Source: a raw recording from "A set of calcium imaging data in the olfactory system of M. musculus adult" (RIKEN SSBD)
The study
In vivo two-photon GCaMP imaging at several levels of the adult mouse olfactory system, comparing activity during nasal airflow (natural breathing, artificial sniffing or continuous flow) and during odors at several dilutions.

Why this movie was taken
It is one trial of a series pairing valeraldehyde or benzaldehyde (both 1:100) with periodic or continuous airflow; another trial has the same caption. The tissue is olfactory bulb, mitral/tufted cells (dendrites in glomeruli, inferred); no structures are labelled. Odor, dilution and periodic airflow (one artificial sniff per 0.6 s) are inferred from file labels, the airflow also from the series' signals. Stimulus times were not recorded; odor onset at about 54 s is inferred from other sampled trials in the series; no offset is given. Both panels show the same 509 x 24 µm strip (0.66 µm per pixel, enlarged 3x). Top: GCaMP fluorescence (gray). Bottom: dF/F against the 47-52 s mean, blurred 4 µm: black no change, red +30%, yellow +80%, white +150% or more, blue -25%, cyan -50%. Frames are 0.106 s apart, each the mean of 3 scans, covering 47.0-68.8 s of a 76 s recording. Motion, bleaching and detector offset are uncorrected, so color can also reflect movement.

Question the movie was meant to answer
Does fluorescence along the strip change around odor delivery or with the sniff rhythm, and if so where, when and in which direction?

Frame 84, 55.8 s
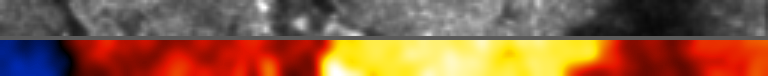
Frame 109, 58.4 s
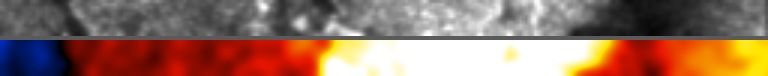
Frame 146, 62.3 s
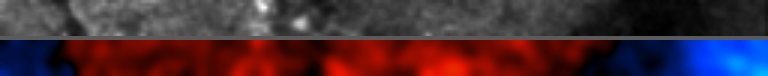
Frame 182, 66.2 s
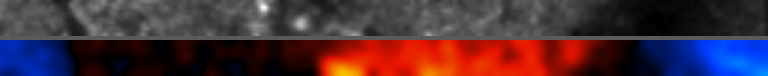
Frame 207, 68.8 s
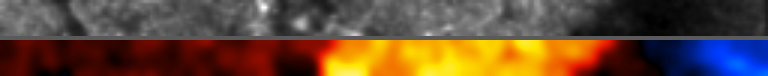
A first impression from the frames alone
Brief lull after the odor plateau, then sniff responses regrow far above their pre-odor size. Seen: the plateau drains to baseline by about 61.2 s. One sniff then gives a crest of only about +14%. From 62.2 s each pulse gives more (+50, +76, +84, +93%), levels near +95% at 64-66 s and slips to about +75% by 68.7 s. The pre-odor swing was about 10% either side of the mean. Simple washout should decline monotonically, so the dip followed by regrowth needs another element. By comparison, a second pulsed valeraldehyde trial repeats it, continuous air gives only a slow rise to about +25%, and benzaldehyde trials keep much smaller swings. Inference: transient post-odor inhibition or receptor adaptation hides a lasting gain of airflow-driven responses, perhaps receptor neurons sensitised to mechanical or residual chemical drive. Re-entry of odorant from tubing or mucus is a serious alternative.

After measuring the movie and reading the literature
After an odor, sniff signals lull, then regrow
In both recordings made with sniff-like airflow, when the smell of valeraldehyde stopped, one patch of a mouse's olfactory bulb fell back to about its ordinary sniff response for a sniff or two, then responded to each sniff more than three times as strongly as before the smell until the excerpt ended about six seconds later; the cause is not known.

Untested first: no odor trace, clean-air switch or axon-terminal recording exists, so the cause is inference. The sample is one strip, with two periodic valeraldehyde trials.

The observation is real in both. In the main trial the glomerular stretch gives ten large odor cycles, drains to baseline near 61.2 s, produces one crest of about +14%, then +46, +72, +78 and +90%, holding near +90% before slipping to +71% by about 68.5 s; the pre-odor range was -13 to +15%. Sniff-locked amplitude is 3.5 times its pre-odor value here and 3.3 times in the second trial. All 78 pixel columns more than double in both trials, and 8 of 8 post-odor cycles exceed the largest of 11 pre-odor cycles. The lull is a return to about the ordinary sniff response, not demonstrated silence.

Artefacts do not explain it. Image shifts stay below one pixel, a sniff-driven reference patch keeps its amplitude and timing, and the left glomerulus gains in 0 of 52 columns. Averaging three scans blunts peaks equally before and after odor. The excerpt ends at 68.8 s, so duration is unknown.

Other trials narrow the cause. In one continuous-airflow valeraldehyde trial the stretch dips and rises again tonically, although odor had produced clear pulses there. A delayed, lasting drive is thus visible without sniffing. Periodic benzaldehyde leaves tonic elevation but no gain, in 0 of 2 trials; it also drove this stretch less, so strength rather than odor identity may matter. Continuous benzaldehyde shows a smaller rise that could be drift.

I favour a lingering odor effect (odorant in mucus, or prolonged receptor-neuron activity), unmasked as adaptation or inhibition wears off. Against it, a valeraldehyde-driven area at far right stays suppressed during the regrowth. That objection is weak: at odor onset in the continuous trial the main stretch stood at 2.15 while that area was at 0.02, so it may be less sensitive or slower. A true gain of the airflow response fits the timing, since post-odor crests fall 18-28 ms after the pre-odor airflow phase but about 80 ms after the odor phase. However, weak odor may also act late in the sniff, a similar lag follows benzaldehyde without gain, and pixel maps do not discriminate. A slow leak from the delivery line is not excluded.

The nearest result I opened is persistent, inverted post-odor activity in mouse glomeruli (PMC13066794), which matches the far-right area and is opposite to the main stretch. What remains unreported in what I read is a lull followed by enlarged sniff responses in the excited glomerulus. The probable source paper could not be opened, so priority is unsettled.

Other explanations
1. Gain of the airflow (mechanosensory) response with no odorant left (about 20%).
For: post-odor crests return near pre-odor airflow timing (18 ms later in Val8, 28 ms in Val7); the right-hand area does not regrow.
Against: the maps do not discriminate (post with pre 0.87, 0.92; post with odor 0.94, 0.92). A 27-41 ms post-odor lag occurs after benzaldehyde without gain. Late timing is also expected of weak odor, and the right-hand area may simply be less sensitive. The continuous-flow rise fits either reading.

2. Re-entry or slow leak of odorant from the line (about 18%).
For: the delay is reproducible (first enlarged crest about 1.8 s after the last odor crest in 2 of 2); no odor trace.
Against: no odor-locked pulses after offset in continuous flow, where odor had been visibly pulsed; timing differs from odor timing. A slow unpulsed leak is not excluded by any measurement here.

3. Rebound from lateral or feedback inhibition in the bulb alone (about 5%; inhibition may still shape the lull). The far-right area falls below baseline after odor, so loss of drive or inhibition exists, but nothing here identifies it.

4. Motion, focus, bleaching, averaging or display (about 2%). Each frame averages 3 scans (0.106 s), about 5.6 frames per 0.6-s sniff; this blunts peaks equally before and after odor and cannot create a 3-fold change. Amplitude ratios do not depend on the baseline window or offset. Excerpting hides 68.8-76 s, so how long the gain lasts is unknown. Sub-pixel to 0.94 px shifts cannot raise 78 of 78 columns.

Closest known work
Nearest: PMC13066794 (opened): mouse mitral/tufted glomerular dendrites, two-photon. Same: odor-specific activity persists for many seconds after offset. Differs: OFF patterns are anticorrelated with ON patterns, which fits the far-right area here and is opposite to the main stretch. Left as new: a lull followed by enlarged sniff-locked responses in the same odor-excited glomerulus; not found in the passages read.

PMC3578271 (opened): OFF responses and post-inhibition rebound in single juxtaglomerular neurons. Differs: OFF or inhibited cells, not regrowth in an excited glomerulus.

PMC4585128 (opened): 30-s odor reduces later glomerular responses for minutes through peripheral adaptation. Differs: opposite sign; tests odor, not airflow.

PMC3610170 (opened): apparent offset responses from sniff bursts in awake mice. Differs: sniff rate here stays at 1.67 Hz and the reference patch is unchanged.

PMC3027679, PMC7378796, PMC13116878 (opened): airflow- or sniff-locked bulb activity. Same: the pre-odor rhythm. Differs: no odor-induced enlargement in the passages read.

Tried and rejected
- Strong active suppression in the lull: lull cycles (0.26 and 0.40 peak-to-peak in Val8 and Val7) are about as large as pre-odor cycles (0.34, 0.37), on a mean slightly above baseline. The Val7 value may include the end of the decay.
- Stronger artificial sniffs after odor: px 0-20 patch unchanged.
- Pixel maps as a test of odor versus airflow drive: all amplitude maps correlate about 0.9.
- Phase as a clean test: the first table had the sign reversed; folded waveforms exposed this and a check corrects it. Odor crests are earlier than airflow crests, so late post-odor crests fit weak odor as well as airflow.
- Far-right suppression as strong evidence against residual odor: weakened by onset data, since that area can be silent while the main stretch is at 2.15 (Val5).
- Small in-phase ripple at far right after odor (0.009 units, about 10% of main): may be scattered light.
- Higher baseline of the main stretch in Bz3/Bz4: brightness scaling and trial order unknown, so not used.

